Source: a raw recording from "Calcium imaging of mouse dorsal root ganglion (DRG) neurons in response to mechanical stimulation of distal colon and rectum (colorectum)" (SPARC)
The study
The authors image DRG kept connected to the colorectum ex vivo, apply mechanical and then chemical stimuli to the gut, and map which neurons respond in thoracolumbar and lumbosacral ganglia.

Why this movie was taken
It is one of many recordings in the collection, not chosen for its content. It shows the L6 DRG of a male mouse (22.8 weeks, zymosan group). VGLUT2 sensory neurons express the calcium sensor GCaMP6f (brighter when calcium rises); widefield. The stimulus, read from the file name, is mucosal shear (fluid flow along the colorectal lining); onset times are not recorded. Only a small share of a ganglion's neurons serve the colon. Top: fluorescence as deposited, reduced in size. Bottom: the same field, aligned, each spot's rise over its baseline relative to its surroundings (black none, white 7%), lightly smoothed in space and time. It hides field-wide changes; focus shifts, movement or debris can light it up, and rings or crescents during shifts are probably dust. 175 frames, one in 12 of 2100, over about 35 s (timed from this mouse's other recordings); brief events can be missed. Scale unknown.

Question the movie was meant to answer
Do any neurons in this ganglion change their calcium signal during mucosal shear, and if so which, when and for how long?

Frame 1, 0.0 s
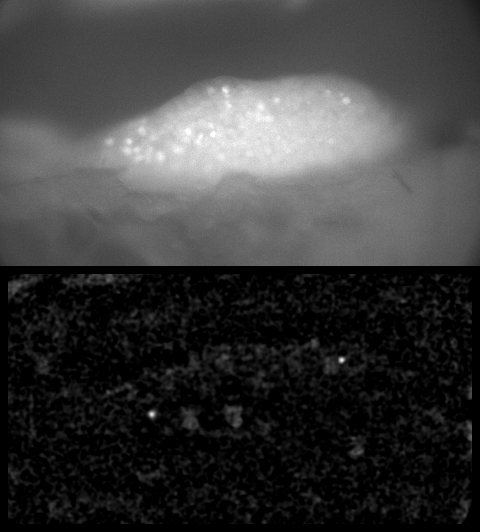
This L6 dorsal root ganglion holds the cell bodies of sensory neurons, each with one axon that splits toward the periphery and the spinal cord. From other work, L6 neurons supplying the colorectum send their peripheral branch through the pelvic nerve and release glutamate centrally, which VGLUT2 loads into vesicles. Fluid shear would deform endings in or near the mucosa, directly opening mechanosensitive channels or perhaps acting through epithelial cells. Spikes that reach the soma open voltage-gated calcium channels, and GCaMP6f brightens, then fades over one to two seconds in DRG somata as calcium is cleared [PMC6513768]. The test is which few somata do this during shear; zymosan, a gut irritant, may have made the afferents more excitable.

Most of the ganglion is quiet now. Dozens of somata stand out in raw fluorescence, especially toward one tapered end, but that reflects sensor level, resting calcium and depth as much as firing. Only two compact, soma-sized spots are clearly above their own baseline, one among the bright cells of the tapered end and one near the opposite upper edge. These two neurons probably have raised calcium already, from ongoing firing or an earlier stimulus; without an onset time, shear cannot be credited. The broader, fainter patches between them are several times wider than either soma, so they are probably dust in the light path.

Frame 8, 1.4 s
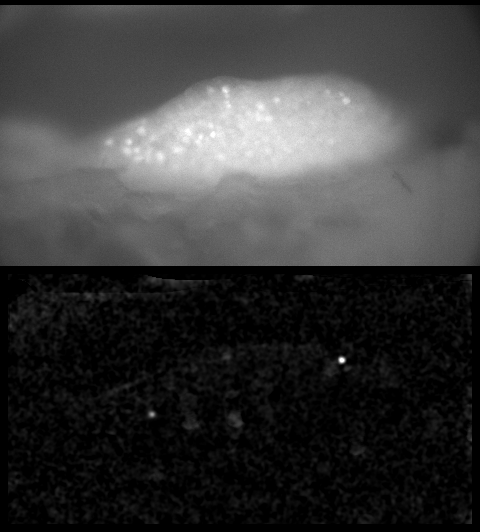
Calcium is rising in one neuron and falling in the other, so the two active cells are not following a shared time course. The soma near the upper edge of the ganglion brightens over the first 0.4 s, from about 11% to 16% above its quiet level in raw fluorescence, and stays high to 1.4 s. A single spike's GCaMP6f signal would probably have begun to decay by then, so repeated firing that keeps calcium channels opening is more likely, though the spikes themselves are not resolved. The soma in the tapered end loses roughly 40% of its rise by 1.0 to 1.2 s but stays above baseline, which suggests less input and calcium being cleared after earlier firing.

No further neuron clearly joins them. The broad patches between the two cells weaken abruptly as the whole field shifts at 1.4 s, which favours movement over calcium. The upper-edge neuron is now the stronger candidate for a shear-driven afferent, but spontaneous firing remains possible.

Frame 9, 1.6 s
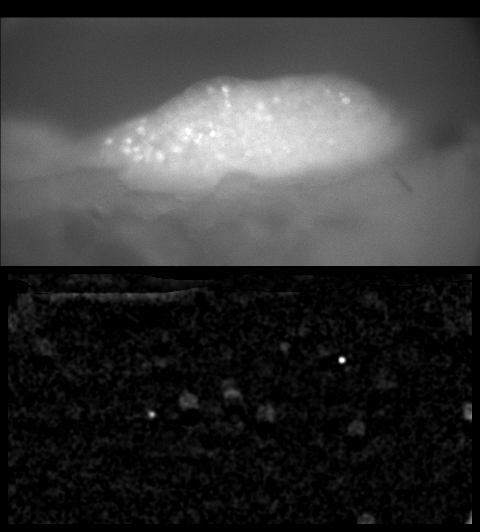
Both active neurons keep their calcium raised, and the tapered-end one gains a little, from about 7% to 9% above its quiet level in raw fluorescence. The upper-edge neuron stays at or near the top of the display range. Both stay compact and fixed to the same place in the ganglion while the field shifts again, which supports real calcium signals in these somata. Renewed spikes could explain the tapered-end rise, but it coincides with the shift, so a slight focus change could contribute.

A faint new spot appears at the ganglion's upper margin, toward its middle. One frame cannot separate a neuron beginning to respond from a focus effect.

The broad patches between the two neurons now sit in new places relative to the ganglion, some with a dark counterpart beside them. A neuron cannot move through the tissue like that, so dust is their best explanation. The shift may reflect tugging on the preparation, but it does not date the onset of shear.

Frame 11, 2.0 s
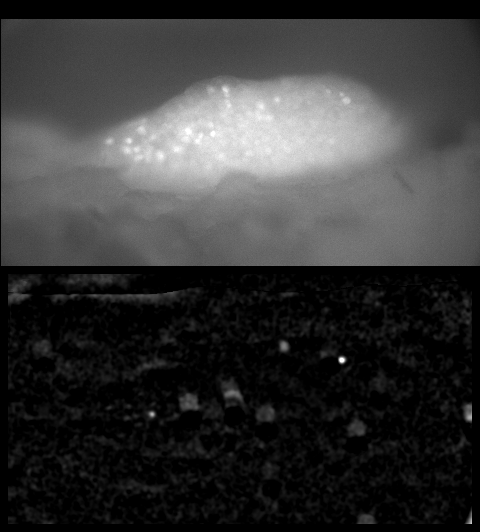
A third neuron probably raises its calcium now. A spot at the ganglion's upper margin, toward its middle, strengthens steadily from 1.6 to 2.0 s and reaches about 7% above its quiet level in raw fluorescence. It stays in one place on the ganglion and has no dark partner, whereas the dust patches shift against the tissue. It is about 1.5 times broader than the tapered-end soma, as an out-of-focus neuron would be, and another recording of this ganglion, labelled as a second layer, shows a compact active soma at the same place. Its rise begins as the preparation shifts, so a focus change may add to it.

The first two neurons still hold raised calcium. The upper-edge neuron has stayed near the top of the display range for well over a second and is still edging up in raw fluorescence, which strengthens the case for repeated firing over a single spike. The tapered-end neuron shows no clear change. Faint flecks among the tapered-end somata appear with the shift, so they are probably bright cells moving slightly, not firing.

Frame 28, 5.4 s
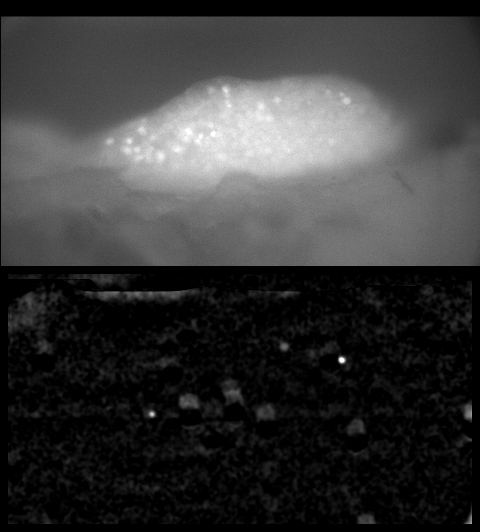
The tapered-end neuron appears to be receiving renewed calcium input, not just clearing an earlier load. Its signal climbs from about 7% above its quiet level at 2.0 s to nearly 11% by 2.4 to 2.8 s, sags to about 6% by 4.4 s, then recovers by 4.8 s and largely holds. Calcium left over from past firing would only decline, so intermittent spikes or short bursts are more likely. In other DRG somata one spike usually adds more than 3% [PMC6513768], so each swing could be only a few spikes, although slight focus changes could contribute.

The upper-edge neuron stays at or near the display ceiling, and raw fluorescence holds at 17 to 19% throughout, now about four seconds. One brief burst is less likely and tonic firing more so. It could be a slowly adapting afferent or a spontaneously active cell; an undated stimulus cannot separate them.

The probable upper-margin neuron peaks at 7 to 8% between 2.2 and 3.2 s, then eases to about 5.5% by 4.4 s and holds. The gradual easing suits an active soma better than the sudden shift that preceded it. The flecks among the tapered-end somata fade, as expected of movement.

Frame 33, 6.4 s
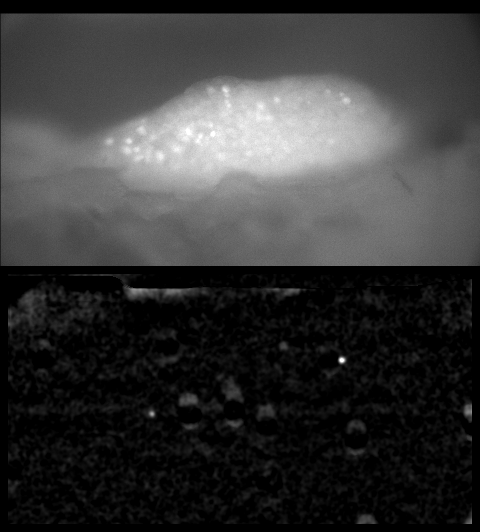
Calcium is probably falling in the tapered-end neuron, but a brief focus change accounts for part of what is seen. Its signal stays at about 9 to 10% above its quiet level until about 6.0 s, then drops to under 6% at 6.4 s. That is the speed expected of GCaMP6f after a spike or short burst as pumps and exchangers clear the load. However, the upper-edge neuron, far away across the ganglion, dips at the same moment, from nearly 18% to 16%, and the upper-margin neuron falls from about 6% to 3.5%. A synchronous dip in three cells that otherwise behave separately points to the tissue leaving focus slightly. The tapered-end cell loses about two fifths of its signal against about a tenth for the upper-edge cell, so some real clearance remains likely.

The upper-edge neuron otherwise stays near the display ceiling, consistent with continued firing. No other cell joins, and nothing here marks the start or end of shear.

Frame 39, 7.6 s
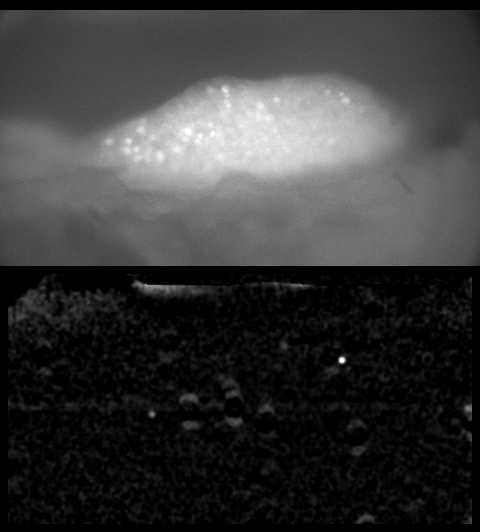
The tapered-end neuron regains some signal and then loses it again, so its calcium input still looks intermittent. It climbs from under 6% above its quiet level at 6.4 s to about 8% by 6.8 to 7.2 s, and slips back to 6% by 7.6 s without reaching baseline. The upper-edge neuron rebounds at the same moment, from 16% to nearly 19%, so part of the early climb is probably focus returning. The later fall is not shared, because the upper-edge neuron ends the interval at least as high, so clearance after one or a few spikes explains that part better.

The upper-edge neuron remains near the display ceiling, now for more than seven seconds, and continued firing still explains this best. The probable upper-margin neuron stays weak, at 3 to 5%. It keeps its place on the ganglion while the dust bands shift, which supports an active soma lying out of focus. No other soma clearly joins, and no coordinated calcium rise marks the shear.

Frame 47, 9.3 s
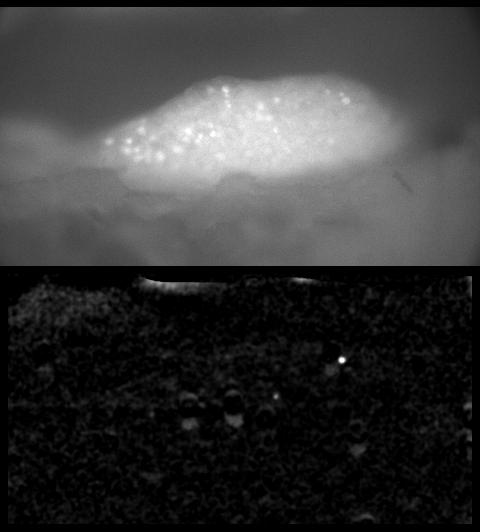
A mid-ganglion neuron is now being recruited, the clearest new response so far. A compact soma emerges near the middle of the ganglion at about 8.0 to 8.4 s and is still brightening at 9.3 s, when it is about 9% above its starting level in raw fluorescence. It lies apart from the fading dust bands, so calcium entry explains it better than movement. GCaMP6f rises within about a tenth of a second after one spike, so a climb lasting more than a second suggests spikes adding up, although smoothing stretches it somewhat. A shear-driven afferent could begin this way, but so could spontaneous firing.

The tapered-end neuron does the opposite: it fades from about 5% to 2% above its quiet level, its lowest yet, as if firing has stopped or slowed and calcium is being cleared. The upper-edge neuron stays near the display ceiling and does not dim in raw fluorescence. The probable upper-margin neuron declines to near baseline by 9.3 s, so three earlier cells now follow three different courses.

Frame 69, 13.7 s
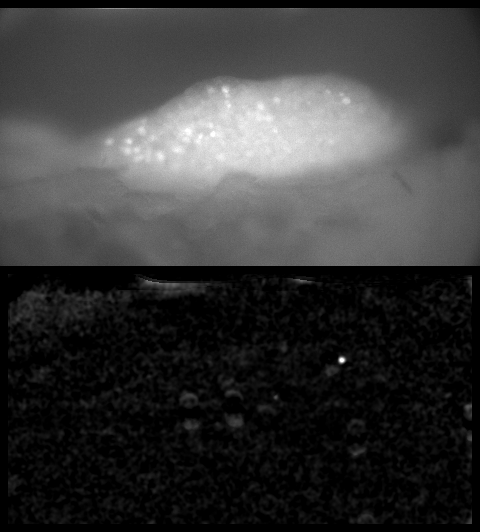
The mid-ganglion neuron peaks and then loses its calcium slowly. Its soma brightens to about 10.9 s, at roughly 11% above its starting level, holds to about 12 s, and has lost a third to a half of that rise by 13.7 s. GCaMP6f returns to baseline within one to two seconds of a spike in DRG somata [PMC6513768], so a decline this drawn out suggests that firing continued and thinned out. An afferent adapting to steady shear could do this, as could a spontaneous bout running down or slow calcium clearance.

The tapered-end neuron brightens weakly at 9.7 s, dips, brightens again at 11.3 s, and cannot be told from background by about 13.5 s. Two small rises of 2 to 4% suit one or a few spikes each, so its firing had paused, not stopped, at 9.3 s.

The upper-edge neuron stays near the display ceiling, which hides a slow easing: raw fluorescence falls from about 19% to 16% above its quiet level, as if its firing is beginning to thin. The line along the ganglion's margin and the returning crescents are probably movement and dust.

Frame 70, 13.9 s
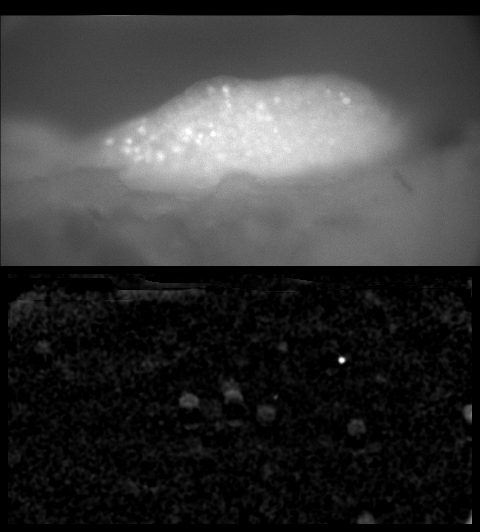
The ganglion's activity changes little over these 0.2 s. The upper-edge neuron keeps its calcium near the display ceiling, and the mid-ganglion neuron holds a residual signal, roughly half of its peak rise, at the same place. A change this slow cannot show in 0.2 s whether a little firing continues or the soma is only clearing its calcium. The tapered-end neuron still cannot be told from background. A faint spot is visible again at the place of the probable upper-margin neuron, but it returns as the tissue moves and needs to strengthen before it counts.

The preparation moves, probably from a tug or fluid motion in the bath, and the ganglion's lower border near the tapered end looks different. Several broad patches change from crescents to fuller discs at the same moment, and a similar one appears outside the ganglion where no cell bodies lie, so these are probably dust and not newly recruited neurons. The compact signals of the two active somata stay fixed through the shift, which supports real calcium, but the movement does not date the shear.

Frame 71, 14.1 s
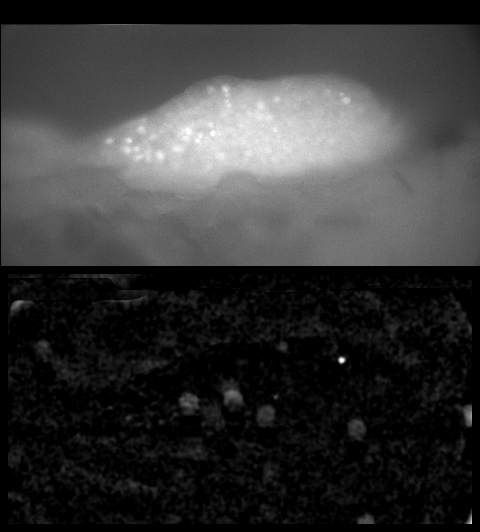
The set of clearly active neurons does not change over these 0.2 s. The upper-edge neuron keeps its calcium near the display ceiling, consistent with continued firing. The mid-ganglion neuron keeps about half of its peak rise, no stronger than before. The faint spot at the place of the probable upper-margin neuron persists without a clear gain. A few faint flecks lie among the tapered-end somata, but they barely exceed the background flicker and accompany another large shift of the preparation. Bright cells moving slightly explain them better than the tapered-end neuron firing again.

The tissue just below the ganglion also looks different after the shift, so the preparation probably tilts or flexes as well as sliding. The broad patches fill out further, including one far outside the ganglion, which supports dust. Flow along the gut could tug on the attached nerve and cause this movement. A similar shift came earlier, however, and nothing here shows what caused either one, so it still cannot date the shear.

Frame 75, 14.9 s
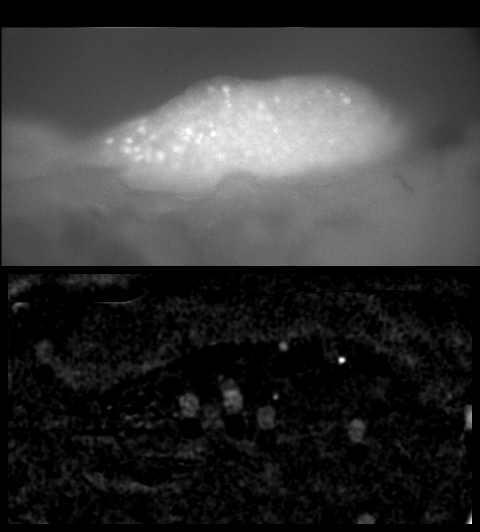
The mid-ganglion neuron stops losing calcium and probably takes in a little more. Its soma strengthens from about 6% above its starting level at 14.1 s to nearly 8% by 14.5 s, and holds at 14.9 s as a compact, brighter spot. Clearance alone can only lower calcium, so a few renewed spikes are likely, although the preparation is still drifting and a slight focus change could contribute.

The probable upper-margin neuron is raised again, from about 3.5% to 5.5%. It comes back at the same place on the ganglion and again begins while the preparation shifts. The same pull could have excited its ending, or tilted the soma closer to focus; this rise cannot separate the two.

The upper-edge neuron stays near the display ceiling, easing only slightly. Flecks multiply among many tapered-end somata together, as thin slivers along with lines at the tissue edges, which points to movement, not group firing.

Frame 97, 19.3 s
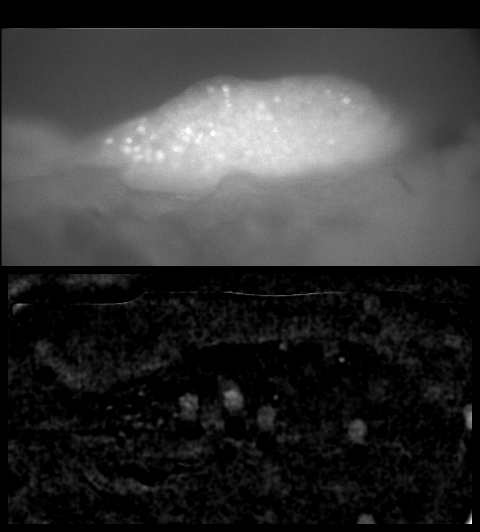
The upper-edge neuron is losing its calcium, probably because its firing is thinning out after about 15 s of raised signal. Raw fluorescence falls from about 14% above its quiet level at 15.3 s to 10% at 16.5 s, rebounds slightly at 16.9 s, then drops to under 6% by 19.3 s. The brighter soma touching it hardly changes, so focus is unlikely to explain the loss. The small rebound suggests a few late spikes, and the slow decline fits sparser firing or slow clearance of a large calcium load. Adaptation, the end of shear or a spontaneous bout running down could each cause it.

The mid-ganglion neuron keeps more than its faint appearance suggests: at 17 s it is still about 8% above its starting level, and it eases to around 6 to 7% by 19.3 s. A signal that lingers this long probably needs occasional spikes, because one response would be gone within two seconds. The probable upper-margin neuron stays raised to about 16.5 s, then fades to about 4%. Flecks persist across many tapered-end somata as the tissue shifts, so movement remains likelier than firing there.

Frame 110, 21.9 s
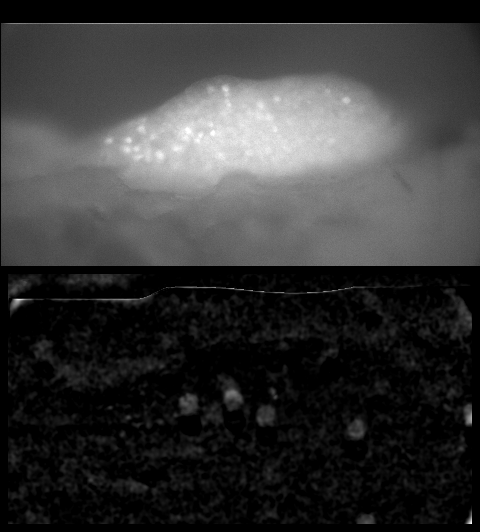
The upper-edge neuron finishes clearing its calcium, so its long period of activity has probably ended. Its soma weakens steadily from 19.3 s, is a trace by 21.1 s and close to background by 21.5 s, while the brighter soma touching it stays visible in raw fluorescence. With no rebound, pumps and exchangers are probably removing the last load with few or no new spikes. The stop could mean adaptation, the end of shear or a spontaneous bout running down.

A second mid-ganglion neuron gives a brief response at 21.7 to 21.9 s. Its spot lies about one and a half soma widths from the first, with the first still faintly visible beside it, so these are probably two cells. The rise is 4 to 5% in raw fluorescence, about what one or a few spikes would give; single spikes usually add more than 3% in DRG somata [PMC6513768].

The first mid-ganglion neuron holds a low, nearly steady signal, so its calcium is not yet cleared. The upper-margin neuron and the tapered-end flecks fade.

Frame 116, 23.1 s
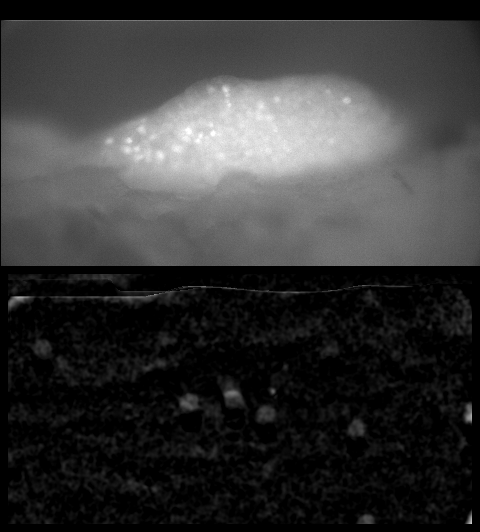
The second mid-ganglion neuron lets one small response fade and then begins another. Its spot weakens to near background by about 22.3 s, roughly half a second after it appeared, as expected of GCaMP6f after one or a few spikes. A compact spot then sharpens at exactly the same place at 23.1 s, not at the first mid-ganglion neuron, which lies about one and a half soma widths away. Returning to the same spot supports a real neighbouring neuron. The new rise is small and appears only in the last frame as the tissue shifts, so it must persist before it counts as renewed firing.

The first mid-ganglion neuron keeps its low signal to about 22.9 s and weakens as the neighbour brightens. The upper-edge neuron shows no compact rebound, which supports the end of its long active period. The upper-margin neuron reaches background too. The slivers among the tapered-end somata fade by 23.1 s, as expected of movement, and the broad rounded patches remain best explained by dust.

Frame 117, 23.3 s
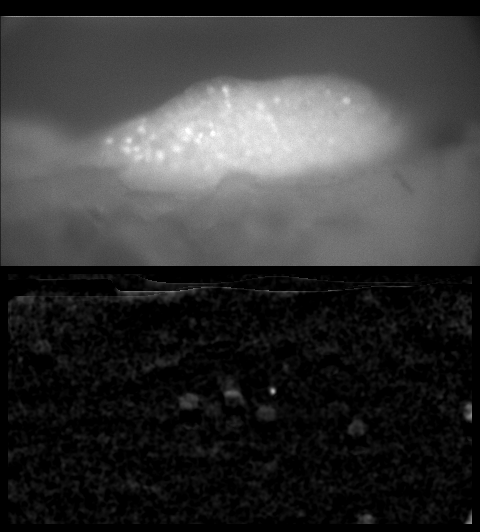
The second mid-ganglion neuron is firing: the compact spot that appeared at 23.1 s persists and nearly doubles over the next 0.2 s, to about 9% above its quiet level, at the same place on the ganglion. Fresh calcium entry is now the best reading. GCaMP6f can rise this fast after one or a few closely spaced spikes, and temporal smoothing may have spread part of this rise back into the previous frame. The preparation shifts again, but the dust patches weaken while this soma strengthens, which argues against a shared movement or focus effect.

The first mid-ganglion neuron does not share the rise; its own signal keeps falling. A neighbour starting as the first cell ends could mean that shear has reached a new stretch of mucosa, or simply two independent cells. The upper-edge, tapered-end and upper-margin neurons show no rebound, so whatever drives this cell does not visibly recruit the others.

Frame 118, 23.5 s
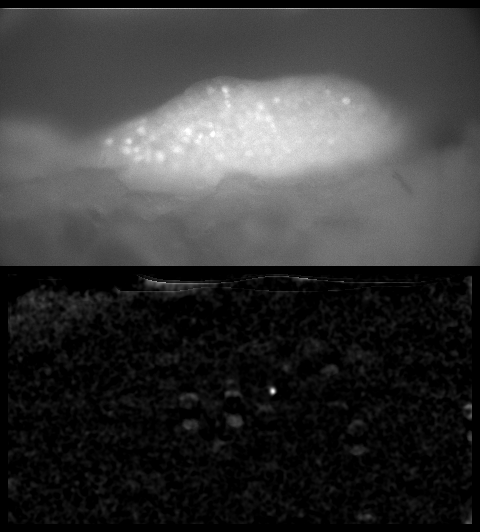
The second mid-ganglion neuron is still gaining calcium. Its compact soma brightens a little more over these 0.2 s without moving on the ganglion, extending the climb to about 0.4 s. A single spike's GCaMP6f signal would probably have levelled off or begun to fall by now, so a short run of spikes is more likely, although temporal smoothing could stretch a briefer rise. The first mid-ganglion neuron beside it is now hard to tell from background.

The preparation jumps again, and several broad patches split into upper and lower copies with similar spacing. Somata cannot duplicate together, so this strongly supports dust that stays put while the tissue moves. The neuron's spot does not split, which favours real calcium. The upper-edge and tapered-end neurons stay indistinguishable from background and no other soma joins, so the renewed drive still appears confined to one cell, with its link to shear unresolved.

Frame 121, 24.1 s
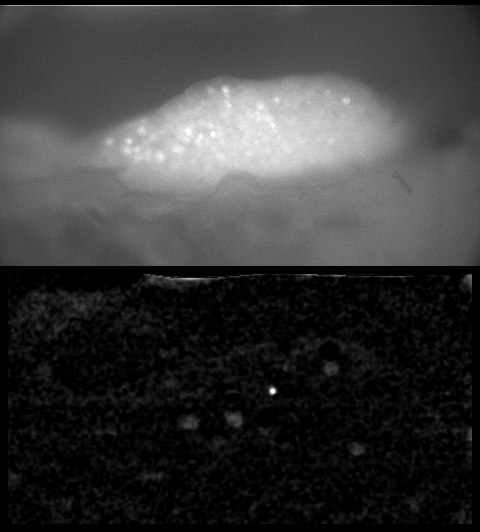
The second mid-ganglion neuron loads calcium quickly, then levels off. Its soma jumps to about 16% above its quiet level by 23.7 s and stays near 15% at 24.1 s, so the climb from 23.1 s took about 0.6 s. That is faster and larger than the first mid-ganglion neuron's climb, which lasted more than two seconds and reached about 11%. Repeated spikes at a higher rate could produce it, though sensor level and calcium buffering also differ between cells. The levelling appears in raw fluorescence as well, so it is not only the display ceiling; calcium entry and clearance are probably near balance.

The other neurons stay indistinguishable from background, and no new soma joins. The upper copies of the dust patches fade while the lower ones persist, so the doubling was probably temporal smoothing across the last jump of the tissue.

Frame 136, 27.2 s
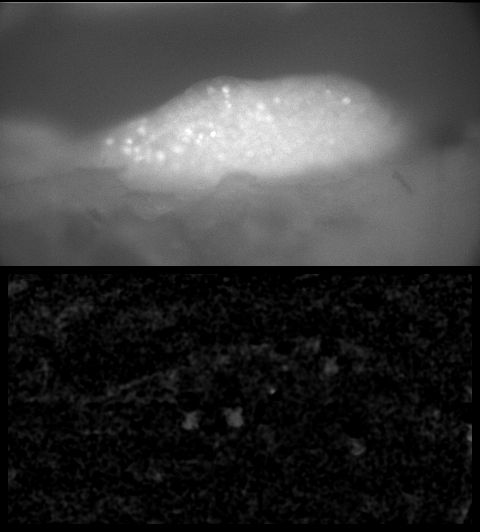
The second mid-ganglion neuron ends its bout and clears its calcium. Its soma stays at 12 to 16% above its quiet level to about 25.7 s, dims to 9% by 26.1 s and is only a faint spot at 27.2 s. About two seconds of high signal outlasts a single spike's GCaMP6f response, so firing probably continued into this interval, then thinned or stopped. The final fall takes roughly 1.5 s, close to the one to two seconds that DRG somata need to clear a spike's signal [PMC6513768], so few new spikes are needed to explain it.

This neuron therefore switches on and off far more sharply than the first mid-ganglion neuron, which took many seconds to fade. Different adaptation of two endings could produce that contrast, but so could different intrinsic firing patterns.

The upper-edge, tapered-end and upper-margin neurons show no rebound, and no new soma joins. The faint line along the ganglion's margin follows a tissue edge, so slow drift explains it better than firing.

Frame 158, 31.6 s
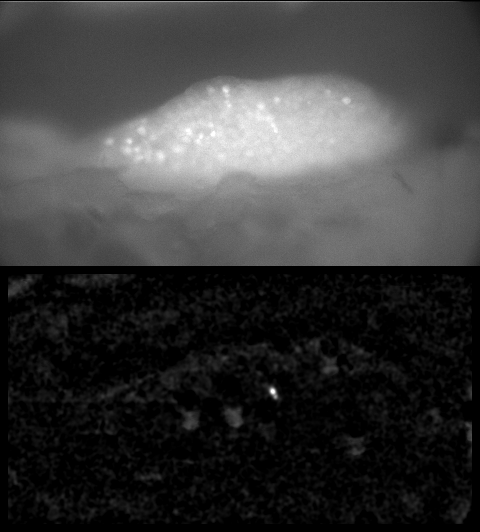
The second mid-ganglion neuron fires a second bout, and the first mid-ganglion neuron beside it becomes active again. The second neuron goes from a faint spot at 27.2 s to about 17% above its quiet level by 28.2 s, dims to half of that by 30.4 to 30.8 s, then recovers within about 0.4 s at 31.0 s, so fresh calcium must be entering. Its two bouts start only about four to five seconds apart.

The first neuron emerges by about 29.4 s and strengthens to 30.8 s while the second dims, then persists to 31.6 s. It sits exactly where the soma active from about 8 s lay. Opposite changes in the two spots argue against movement or blur from one into the other, and support two cells. Shared input from the gut could recruit both; coupling through satellite glia, reported to increase in DRG after colonic inflammation in mice [PMC4602093], is another possibility. The upper-edge, tapered-end and upper-margin neurons show no rebound.

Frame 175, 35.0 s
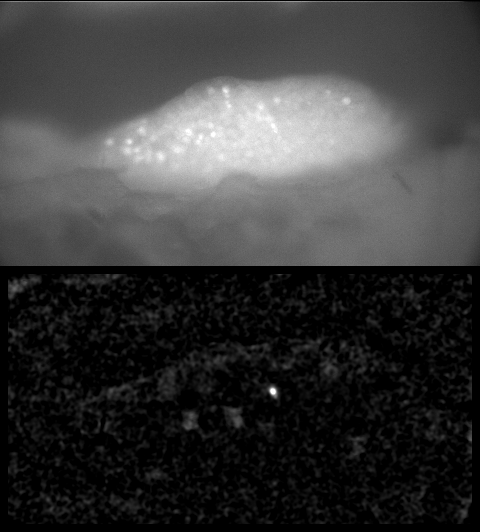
The second mid-ganglion neuron keeps firing to the end of the recording, while the first clears part of its calcium. The second soma stays at or near the display ceiling from 31.6 to 35.0 s, and raw fluorescence holds at roughly 12 to 17% with no decline. A plateau this long needs repeated calcium entry. This bout has now lasted about seven seconds without ending, much longer than its first. The first neuron drops from about 9% to 6% above its starting level by 32.2 s, then holds as a small spot beside its brighter neighbour to 35.0 s. It is therefore not silent, though spill-over from the neighbour adds a little. Its partial fading while the second stays bright weakens tight coupling between them.

The upper-edge, tapered-end and upper-margin neurons show no rebound; the margin line and fixed broad patches still look like tissue edge and dust. Overall, four neurons changed calcium clearly and a fifth, at the upper margin, probably did, each on its own schedule. That suits sparse afferents with different adaptation, or spontaneous firing; without an onset time, shear remains unproven.

